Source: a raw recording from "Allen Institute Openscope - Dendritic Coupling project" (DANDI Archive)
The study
Awake head-fixed mice, free to run on a wheel, watch Gabor sequences or natural movies whose learned patterns are violated in later sessions. Two depths of visual cortex are imaged at once to ask whether coupling between apical dendrites and somata depends on how well visual input matches predictions.

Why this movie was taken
It is one excerpt of many, not chosen for what it shows, so it may be uneventful. Male mouse 634402 (Cux2-CreERT2;Camk2a-tTA;Ai93, 142 days old), primary visual cortex; GCaMP6f in layer 2/3 pyramidal neurons brightens as calcium rises. Left: nominal 42 µm, aimed at apical dendrites (may include upper somata). Right: nominal 168 µm, aimed at cell bodies. Bright cells can ghost at the same spot in the other panel. Clip 0 to 50.17 s, 160 frames, each averaging 3 raw frames taken at 9.5 Hz (about 0.3 s), so brief events are blurred. Authors motion-corrected and denoised; fixed contrast set separately per panel; scale not recorded. Movies: 'flower' forward 0.8-9.8 s; 'worms' forward 10.8-19.8; 'flower' reversed then forward 20.8-29.8; 'worms' reversed 30.8-39.8; 'Touch of Evil' reversed 40.8-49.8; blank screen between. Recorded running speed is 0 throughout.

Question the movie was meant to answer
How does activity in each plane vary over time, and does it relate to the movies, their playback direction or the other plane?

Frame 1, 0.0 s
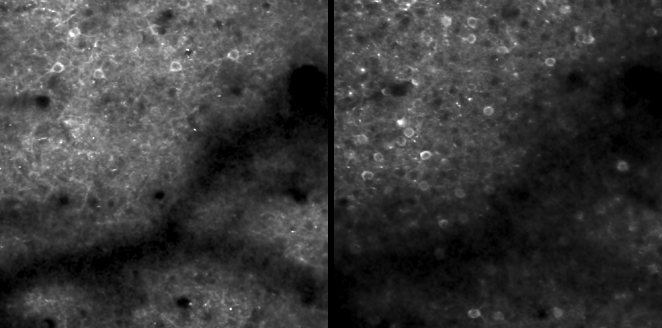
Layer 2/3 pyramidal neurons receive visual input mainly on basal and proximal dendrites, while their apical tufts in layer 1 collect long-range feedback and other contextual input. In other work, tuft and somatic calcium can be strongly coupled, through back-propagating spikes or dendritic events, or can partly separate. The experiment asks whether that coupling depends on how well the images match learned expectations, with calcium-bound GCaMP6f as an indirect, slower readout of spiking and dendritic calcium entry.

The deep plane holds many cell bodies seen as rings, because the sensor fills the cytoplasm and is largely excluded from the nucleus. The shallow plane is mostly a mesh of fine dendrites and axons, with bright puncta that are probably processes cut in cross-section. Its few rings have no bright counterparts at the same spots in the deep plane, so they are probably upper somata rather than ghosts. A large branching surface vessel probably casts the dark band across both planes, hiding the neurons beneath it.

The mouse is still and the screen blank, 0.8 s before 'flower'. Most somata are dim or moderate; one filled, bright body beside a ring could be active or simply strongly expressing. A single frame cannot separate these, so it serves as a baseline.

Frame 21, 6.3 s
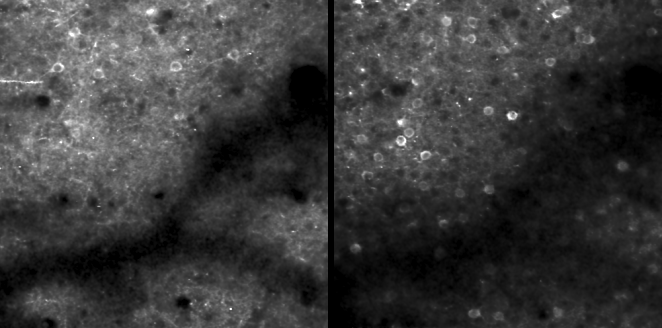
Layer 2/3 is firing sparsely: a few neurons produce large calcium transients while most stay near baseline. In the deep plane, a soma at the vessel's edge fires twice, peaking at 0.9 s and, more strongly, at 2.5 s. It falls to about a third of its peak in between and then clears over several seconds, so it probably fired two bursts followed by weaker firing. Its first rise straddles 'flower' onset at 0.8 s, so it could be visual or spontaneous. A small deep body flares only around 0.6 s. A soma across the vessel peaks at 5.4-5.7 s and has dimmed by 6.3 s, when several others brighten together.

At 6.0 s a long straight shallow process, beginning to light at 5.7 s, peaks in the same averaged frame as a bright deep cell at the upper edge, and both are dimming by 6.3 s. The process lies well to the side of that cell, with nothing bright beneath it, so it is not a ghost. It is probably a dendrite, either of that cell or of another driven at the same moment. A compact shallow spot at the upper edge also lights without a deep match. The shallow spots directly over the active deep somata are probably ghosts, weaker copies of the deep signal.

The filled body stayed steady, favouring strong expression over a transient.

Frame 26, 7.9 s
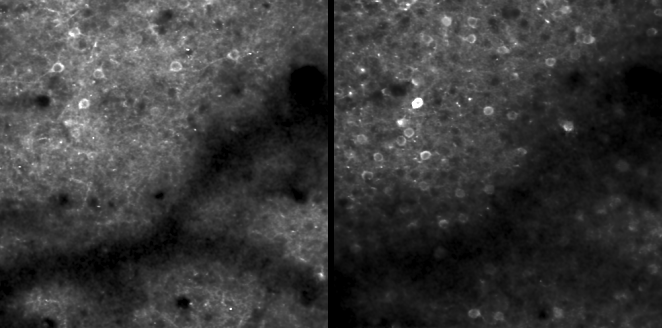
The active set of layer 2/3 neurons turns over within 'flower'. In the deep plane, the two brightest somata of 6.3 s hold through 6.6 s, fall together to about a third of their peak by 6.9 s and are near baseline by 7.6 s. This shared timing fits common input, perhaps from movie content, but one presentation cannot rule out chance. A soma that was a faint ring at 7.3 s is then saturated at 7.6 s and still bright at 7.9 s, probably from a burst of spikes. Another, at the vessel margin, rises alongside it and is brighter still at 7.9 s.

In the shallow plane, the ring appearing with the flaring soma sits at the same spot, at about a third of its strength, so it is probably its ghost, not dendritic coupling. The upper-edge spot peaks at 6.6 s; it and the straight process have largely faded by 7.3 s. Across the vessel, a branched process rises at 6.9 s, peaks at 7.3 s, is halved by 7.6 s and gone by 7.9 s, with no matching bright deep soma. A separate compact shallow body with an upward process flares near it at 7.6 s, also unmatched. Both are probably dendritic, but without their somata, local events cannot be distinguished from back-propagation.

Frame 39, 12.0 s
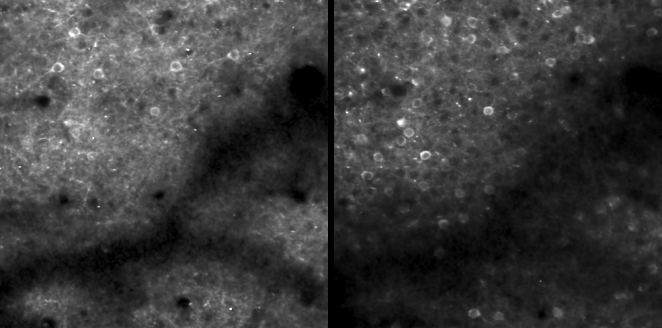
Layer 2/3 returns to sparse, low activity as 'flower' ends, and the blank gap and first 1.2 s of 'worms' bring no obvious population-wide response. In the deep plane, the saturated soma and its partner at the vessel margin are both near baseline by 8.5 s. So quick a fall fits brief bursts that stopped, after which pumps and buffers cleared the calcium. The shallow ring vanishes with that soma, strengthening the ghost reading.

Smaller events are staggered. The ring beside the filled body peaks briefly at 9.2 s, and the compact shallow body across the vessel flares again in the same frame. A deep soma across the vessel is already rising at 9.5 s, peaks at 9.8 s and fades by 10.4 s. Its rise began before the movie ended, so screen blanking did not start it; it was responding late in 'flower' or firing spontaneously.

In the shallow plane, a long, branching, near-vertical process lights along its length at 10.7-11.0 s, across 'worms' onset, and is almost gone by 11.4 s. No deep structure brightens with it, so it is probably a dendrite with a local or back-propagated event.

Another deep soma flares modestly at 9.5 s, decays to a little above its earlier level by 11.4 s and begins to climb again from 11.7 s, so its firing is not tied to one movie. The faint shallow ring matching its position is probably its ghost.

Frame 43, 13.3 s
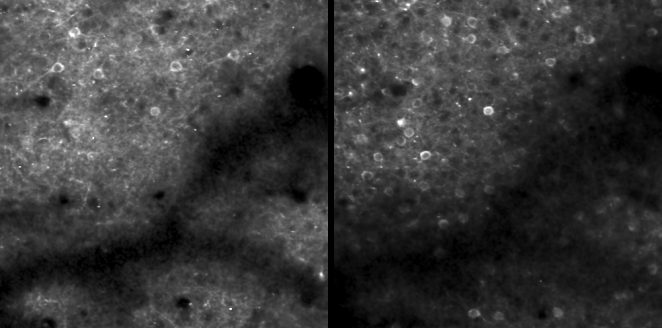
Several layer 2/3 neurons fire together about 1.5 s into 'worms', led by one that had been only weakly active. Its deep soma climbs from a ring at 12.0 s to saturated at 12.3 s, then dims over about a second, ending above its level before the burst. A burst on top of weak firing would explain this, with calcium cleared more slowly than it entered. The shallow ring at the same spot brightens and fades in step, with the outline of a cell body rather than a thin dendrite, which strengthens the ghost reading.

Three deep structures along the upper edge also peak at 12.3 s and fade by about 13 s. One is a soma that fired near 6 s in 'flower', so it is not tied to 'worms'. A small deep body that flared at 0.6 s fires at 12.6 s. Shared 'worms' input could recruit this set, but so could coincidence, as one presentation cannot separate them.

In the shallow plane, the compact body across the vessel brightens at 12.9 s and persists, weaker, at 13.3 s, as it did near 7.6 and 9.2 s. The deep plane there shows only a faint trace, so this is probably a recurrent dendritic event or a small superficial cell. Most other neurons stay unchanged.

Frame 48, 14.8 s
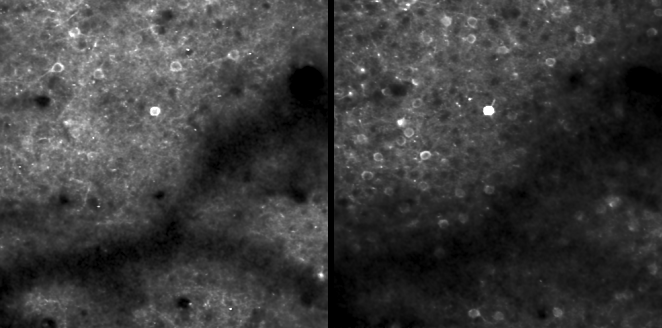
The layer 2/3 neuron that burst at 12.3 s fires again, about 4 s into 'worms', and more strongly. Its deep soma dims gradually to a ring through 14.5 s, then is saturated by 14.8 s, so calcium rose within about one averaged frame, probably from a dense spike burst. A short process beside it lights up too, probably a proximal dendrite invaded by the same spikes. The shallow ring at this spot jumps in step and keeps its cell-body outline, again more like a ghost than dendritic coupling. Two bursts in one presentation could reflect movie content or the cell's ongoing activity.

The shallow spot across the vessel fades by 13.9 s, recovers, peaks again at 14.5 s and is weaker at 14.8 s. This looks like a repeated dendritic event, with its parent still unknown; it peaks before the strong somatic burst, which argues against a ghost of that cell. A deep soma across the vessel brightens modestly from 14.5 s. Most others hold steady.

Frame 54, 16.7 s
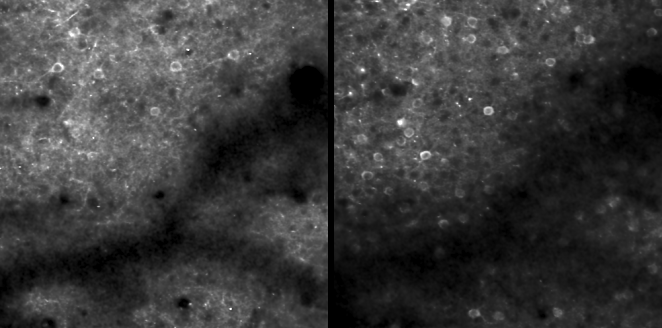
The layer 2/3 neuron that burst at 14.8 s stops firing hard and clears its calcium. Its deep soma stays saturated through 15.8 s, is a ring again by 16.1 s and keeps dimming to 16.7 s. Its short process peaks at 15.1 s and is faint by 15.5 s, consistent with faster extrusion in a thin dendrite, where membrane area is large for the volume, though saturation hides the soma's own decay. The matching shallow ring peaks and fades with it, as a ghost would.

The deep soma across the vessel has two peaks, at 15.1 s and more strongly at 15.8 s, then nears baseline by 16.7 s, probably from two bursts. Its partial overlap with the first cell gives little evidence of shared 'worms' input.

In the shallow plane, the spot across the vessel fades. At 16.1 s two thin, straight processes light up. One near the upper edge persists, weaker, at 16.7 s. The other, at the side, is the process that flared at 6.0 s, and again the deep cell at the upper edge peaks in the same frame. The process is not above that cell, so ghosting cannot link them. A second joint event makes a dendrite of that cell, or input shared by two cells, more likely than chance overlap. Both joint events also fall about 5.2 s into their movie, though the movies differ.

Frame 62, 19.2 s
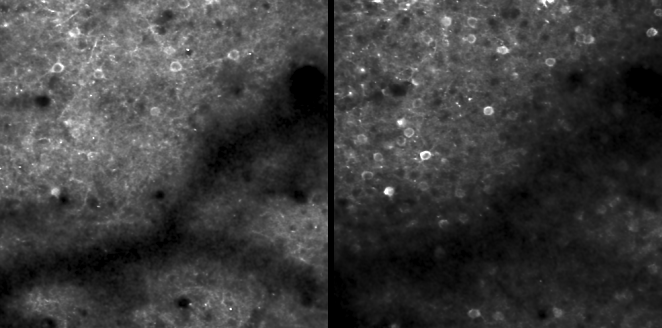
Two layer 2/3 neurons start bursting within the same averaged frame, about 7 s into 'worms', then diverge. The neuron that burst at 12.3 and 14.8 s brightens slightly by 17.7 s and peaks at 18.0 s, its third strong burst in this presentation. It then flares again, less strongly, at 18.9 s and is a moderate ring by 19.2 s. A soma near the vessel margin goes from a dim ring to saturated at 18.0-18.3 s, fades to a quarter by 18.9 s, then flares again at 19.2 s. The joint start could reflect shared movie content, but the second flares come in sequence, the first cell fading as the other rises, which suggests at least partly separate drive.

A short process nearby in the deep plane lights briefly at 18.0 s, probably a neurite of an unidentified cell. By 19.2 s other deep cells have brightened together, including a soma near the upper edge that began rising by 18.9 s, structures along the edge itself and a soma at the far side. This is the largest number of deep cells seen active at once so far, so late 'worms' frames may drive them in common, though one presentation cannot show it.

Shallow spots follow the two bursting somata at matching positions, as ghosts would. The upper-edge shallow process is fainter by 19.2 s, with no clear link to these bursts.

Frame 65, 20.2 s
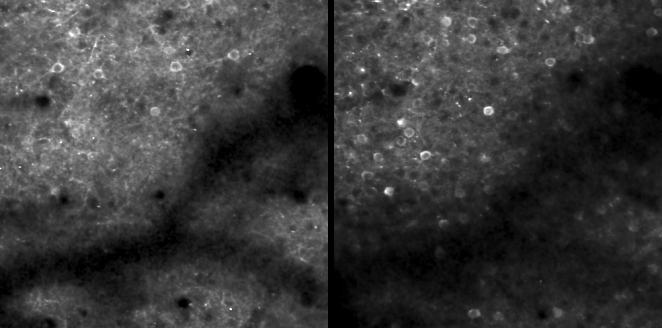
Several layer 2/3 neurons that were active late in 'worms' go quiet around its end at 19.8 s, but others do not follow. In the deep plane, the vessel-margin soma fires harder, saturating at 19.6 s, stays bright at 19.9 s and is much dimmer by 20.2 s. The far-side soma, one near the upper edge and another just below it hold through 19.6 s and drop together by 19.9 s, while a bright ring deeper in the field was already fading before offset. Loss of visual drive could explain the shared drop, but so could separate bursts ending, and calcium lags spiking.

The repeatedly bursting neuron keeps its calcium up and brightens slightly in the blank, so it does not need an ongoing movie to fire. A diffuse, star-shaped glow appears by 19.9 s and persists, probably a defocused soma or dendritic branch point, perhaps responding to offset.

Shallow spots at the positions of the vessel-margin and upper somata fade with them, again as ghosts would, and no clear independent dendritic event appears.

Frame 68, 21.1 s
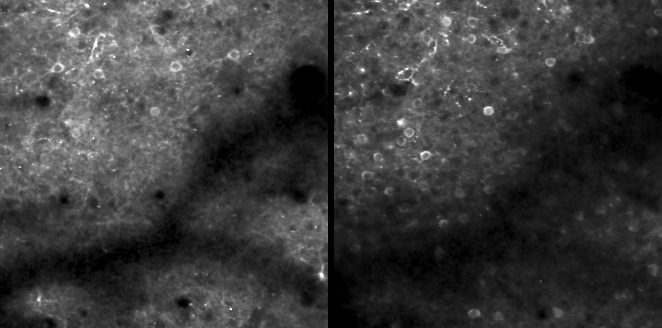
An arbor of fine processes takes up calcium almost together. At 20.8 s the deep branches are faint; by 21.1 s, just after 'flower' begins in reverse, beaded branches light up, running from near the upper edge down to a loop beside a dark vessel. They converge on a filled, round body that has itself begun to brighten slightly, so the branches probably belong to one cell. They are probably dendrites invaded by spikes, though beaded axons or several cells are possible. It could be a response to movie onset, but one event cannot show that.

The shallow plane lights in the same frame. A straight process and an arch beside it brighten at least twice as much as the deep plane does at the same spots, whereas ghosts of deep cells are only about a fifth to two-fifths as bright. These are therefore probably real shallow branches of the same arbor. Two shallow flares across the vessel, one of them the compact body seen several times before, lack bright deep matches and are probably separate dendritic events.

The repeatedly bursting soma peaks at 20.5 s, then dims; another upper soma peaks at 20.8 s and fades. The star-shaped glow was brief, gone by 20.5 s.

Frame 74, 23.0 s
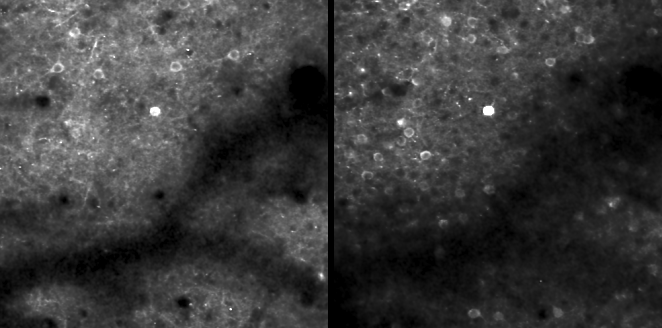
The fine arbor completes one brief, near-synchronous calcium event about 0.7 s after reversed 'flower' begins. Its deep branches, including the loop by the dark vessel, peak together at 21.5 s, fall below half by 22.1 s and are nearly back to baseline by 22.4 s. That speed favours spikes in neuronal processes; in other work, global astrocyte calcium elevations last several seconds (PMC5524333). The round body where the branches meet peaks with them but declines more slowly, still at about a third at 22.4 s. That fits a soma, or a thick trunk passing through this plane, clearing calcium behind its thin branches.

Some shallow signal is ghosting: the loop has a partial shallow copy at ghost strength. But the shallow arch, the straight process and several upper-edge branches are too bright for ghosts, and some lie where the deep plane is dim. The arbor therefore probably spans both depths, like an apical dendrite dividing on its way up, with calcium rising at both depths within one frame.

The compact shallow body across the vessel stays bright through 22.7 s. The ring beside the filled body peaks modestly at 22.1 s. The repeatedly bursting neuron, quieter from 21.5 to 22.4 s, rises at 22.7 s and saturates at 23.0 s with its shallow ghost. Having also burst during 'worms', it is not selective for one movie. A vessel-margin soma flickers at 22.7 s, and one across the vessel brightens at 23.0 s.

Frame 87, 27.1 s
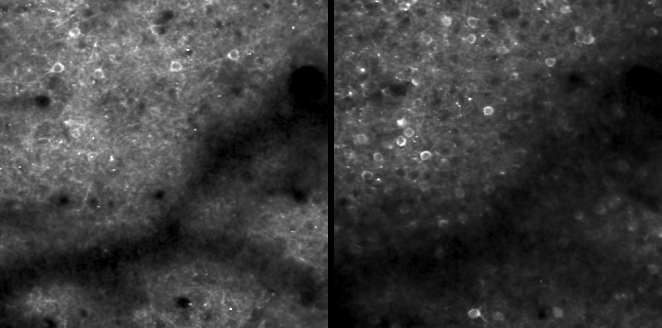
Layer 2/3 settles after the neuron that has burst repeatedly stops its strong burst, about 2.5 s into this 'flower' presentation. Its deep soma dims from saturated to a ring by 24.0 s, lingers at that level to 24.6 s, then clears to near its starting brightness by 25.6 s. The brief shoulder probably marks a few more spikes before it fell silent. It climbs again, modestly, from 26.2 s to 27.1 s. The soma across the vessel peaks later, at 23.7 s, and is near baseline by 25.2 s, which fits separate drive.

At 24.9 s the long, branching shallow process that lit around 11.0 s flares again along its length, with no bright deep match, and is nearly gone by 25.6 s. Two whole-process events mark it as one recurrently active dendrite, although back-propagated and local events remain indistinguishable. A deep cell at the upper edge flares one frame later, at 25.2 s, but it was not active at 11.0 s, so nothing connects them. The reverse-to-forward switch falls somewhere in this presentation, but no population-wide response marks it.

By 27.1 s a ring below the filled body has brightened, and a lower-edge soma has too, along with a short process probably invaded by its spikes.

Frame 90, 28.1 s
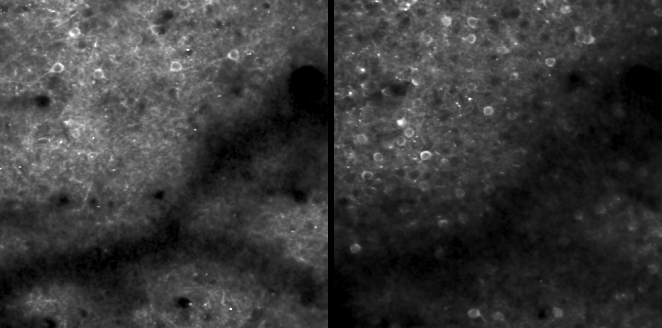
Layer 2/3 swaps one small set of active cells for another late in this 'flower' presentation, with no population-wide change. In the deep plane, the ring below the filled body dims by 27.5 s and is faint by 27.8 s. The lower-edge soma fades more gradually, its short process weakening with it, as expected if spikes had filled both with calcium and then stopped. The repeatedly bursting neuron also declines after 27.1 s, along with its faint shallow ghost, so its slight rise did not become another strong burst. As these cells clear calcium, the vessel-edge soma that burst twice in the opening seconds reappears. It goes from barely visible at 27.5 s to a modest ring at 27.8-28.1 s, less than a fifth of its early peak, so it probably fired only a few spikes.

In the shallow plane, a small wedge-shaped structure lights at 27.1 s, is bright through 27.5 s and nearly gone by 28.1 s. It lacks a bright deep counterpart, so it is probably a dendritic segment or branch point clearing calcium, though its parent cell is unknown. The staggered timing suggests separate drive or ongoing activity rather than one shared movie event.

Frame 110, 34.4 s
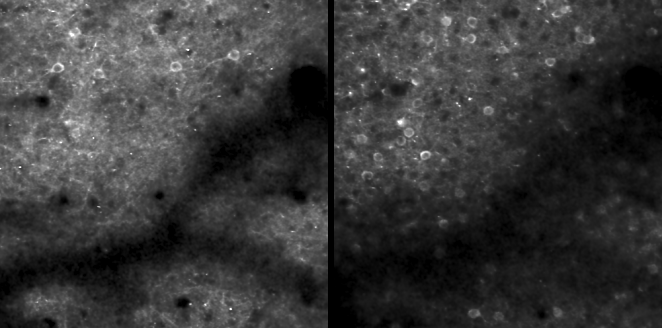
A layer 2/3 neuron fires a strong burst late in 'flower', then goes quiet, and reversed 'worms' begins at 30.8 s without an obvious population-wide response. The vessel-edge soma first dims at 28.4 s, its small event over, while an upper soma flares briefly, peaking at 28.7 s. The vessel-edge soma then jumps to saturation by 29.0 s with a faint process above it, probably a proximal dendrite invaded by the same spikes. It stays near saturation through 30.0 s, is fading at 30.3 s in the blank and is dim by 31.2 s. This course fits about a second of sustained firing followed by calcium clearance. The shallow spot brightens and fades with it at the same position, as a ghost would.

At 32.2 s, 1.4 s into reversed 'worms', a star-shaped deep structure near the vessel flares with no shallow match and is gone by 33.4 s. It is probably a dendritic branch point or a defocused soma, and could reflect movie content or spontaneous firing. The upper-edge soma that fired near 6 and 12.3 s fires again, peaking at 33.8 s and already fading by 34.4 s. Most other somata hold steady, and this is among the quietest stretches so far.

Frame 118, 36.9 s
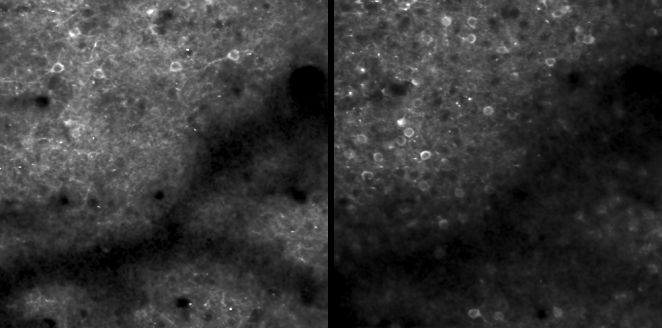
A shallow neurite and a deep cell fire together again, about 5 s into reversed 'worms', while most layer 2/3 somata hold steady. The straight neurite begins to brighten at 35.7 s, peaks along its visible length at 36.0 s and is faint by 36.6 s. Its near-synchronous rise and quick clearance fit voltage-driven calcium entry into a thin dendrite, by back-propagating spikes or a local dendritic event, though an axon is possible. No deep process lights beneath it, so a ghost is unlikely.

The deep cell at the upper edge also rises at 35.7 s and peaks at 36.0 s, fading more slowly, to about a fifth by 36.9 s. This is the third time the pair has peaked in the same averaged frame, after 6.0 and 16.1 s, and the two have been quiet together in between. The simplest reading is one neuron, with spikes or a dendritic event filling both soma and dendrite, and the thin dendrite clearing first. Two separate cells sharing input would look the same, and no connecting process is visible. All three events come 5.2-5.3 s after a movie starts, yet the movies and directions differ, so shared frames cannot explain them simply.

A small soma across the vessel is also modestly brighter at 35.7 s and dim by 36.0 s.

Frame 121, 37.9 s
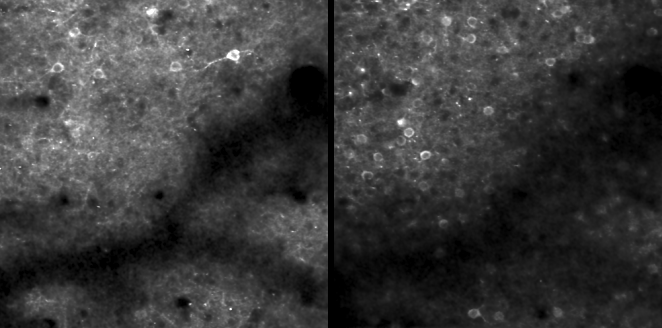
A superficial neuron fires a strong burst about 6.7 s into reversed 'worms', and here soma and neurite light up together in one plane. In the shallow plane, its soma is a moderate ring with a faint process at 36.9 s. Both brighten by 37.2 s and peak at 37.5 s, along with a short process on the opposite side. By 37.9 s the long process has dropped to about two-thirds of its peak while the soma has lost less, as expected if a thin neurite clears calcium somewhat faster. The deep plane shows only a faint copy at ghost strength, so this is a real upper soma. The neurite is probably a sideways-running dendrite invaded by the cell's own spikes, although 0.3 s frames cannot show whether soma or dendrite led.

A compact shallow body at the upper edge, which flared during 'flower' and modestly in 'worms', is already bright at 36.9 s, one frame before the soma, and also peaks at 37.5 s without a strong deep match. In those earlier flares the soma stayed quiet, so the two are not simply one cell; their near-joint burst could reflect shared input or coincidence. Most deep somata hold steady.

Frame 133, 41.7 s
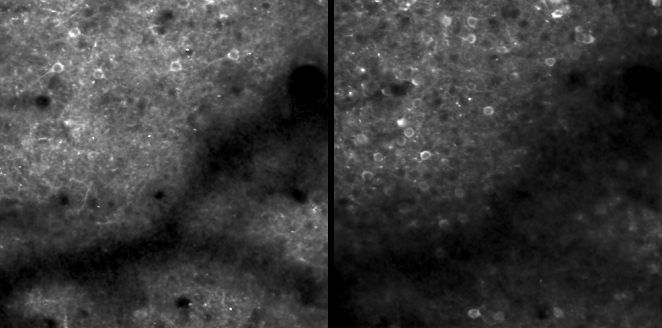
Layer 2/3 activity clusters around the end of reversed 'worms' and again just after 'Touch of Evil' begins. The superficial neuron's burst ended earlier: its soma is a moderate ring again by 38.5 s, and the compact body at the upper edge has nearly faded.

A small star-shaped shallow structure beside a vessel brightens from 38.5 s, stays bright through 39.4 s and is gone by 40.4 s. Without a bright deep match, it is probably a dendritic branch point with a local or back-propagated event.

In the deep plane, the lower-edge soma is rising at 39.4 s, before the movie ends, and saturates at 39.8 s with its short process, much as both brightened together near 27 s; it is a ring by 40.4 s. In the averaged frame at the 39.8 s offset, two upper deep somata and a branched shallow structure also begin to rise, all peaking at 40.1 s. This could be a small offset response, though late-movie drive or coincidence would look similar.

The upper-edge soma of that group falls to about a quarter by 40.7 s, then fires a separate burst, climbing at 41.3 s and peaking at 41.7 s. A second edge structure, which had also fired with it at 12.3 s, and a star-like deep structure rise from 41.0 s. 'Touch of Evil' began at 40.8 s, so an onset response in a few cells is possible.

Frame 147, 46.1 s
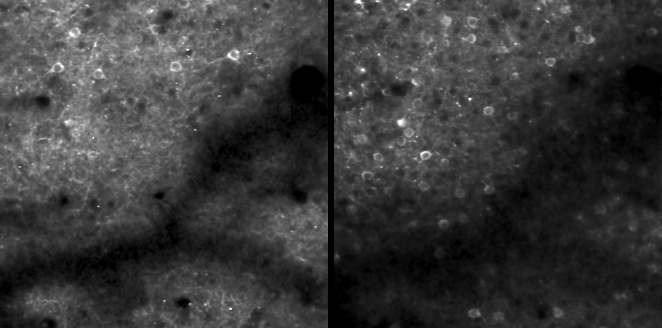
A superficial layer 2/3 neuron fires another burst about 5 s into reversed 'Touch of Evil', while most of the population stays quiet. In the shallow plane, its soma is a moderate ring through 44.5 s, climbs at 45.4 s, peaks at 45.8 s and has lost two-thirds of the rise by 46.1 s. Its long sideways process follows, more modestly. This is the cell that burst near 37.5 s, at the same place and with the same process, so it is not strictly selective for one movie, although features the movies share remain possible. The process was probably invaded by the cell's own spikes. The compact upper-edge body again fires with it, also peaking at 45.8 s; a second joint burst favours shared input over coincidence.

At 46.1 s the deep cell at the upper edge peaks once more, 5.3 s into the movie, but the straight shallow process that accompanied it at 6.0, 16.1 and 36.0 s stays dark. If they belong to one neuron, the dendrite did not follow this time. In slices, back-propagating spikes can fail to evoke calcium influx in some layer 2/3 branches (PMC8979587). If they are two cells, their shared input did not recruit both.

The upper-edge soma bright at 41.7 s is dim by 42.3 s, although the movie continues. The neuron that burst repeatedly earlier holds a steady ring. Two somata near the vessel peak at 45.8 s and are already fading at 46.1 s.

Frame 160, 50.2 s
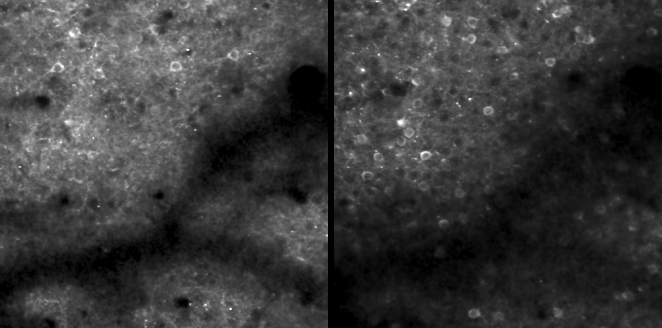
A superficial layer 2/3 neuron stops bursting well before reversed 'Touch of Evil' ends, so its calcium falls while the movie continues. Its shallow soma and its long sideways process fade together, both near their resting level by 46.7 s. At 48.0 s several short neurite segments light up on the opposite side of that soma and nearby, fading by about 49 s. The soma and its long process do not brighten with them, and the segments lack deep matches, so they are probably dendrites of another cell or a local event.

In the deep plane, activity stays brief and staggered: a body near the vessel flares at 47.0 s, and two small structures flare together at 48.3 s. At 49.5 s the upper-edge soma that has fired several times saturates again. A compact, star-like structure beside a steadily bright ring flares with it, as it did shortly after 'Touch of Evil' began. By 50.2 s the soma has lost half its rise and the structure is faint. Both began rising by 49.2 s, before the 49.8 s offset, so screen blanking did not trigger them; shared late-movie input remains possible.

Most neurons are unchanged 0.4 s into the blank. Across this clip, sparse, staggered events show no clear link to playback direction. One pairing, between the straight shallow process and a deep edge cell, recurred in three of that cell's four events, so coupling between planes is suggested in a single case and not established.

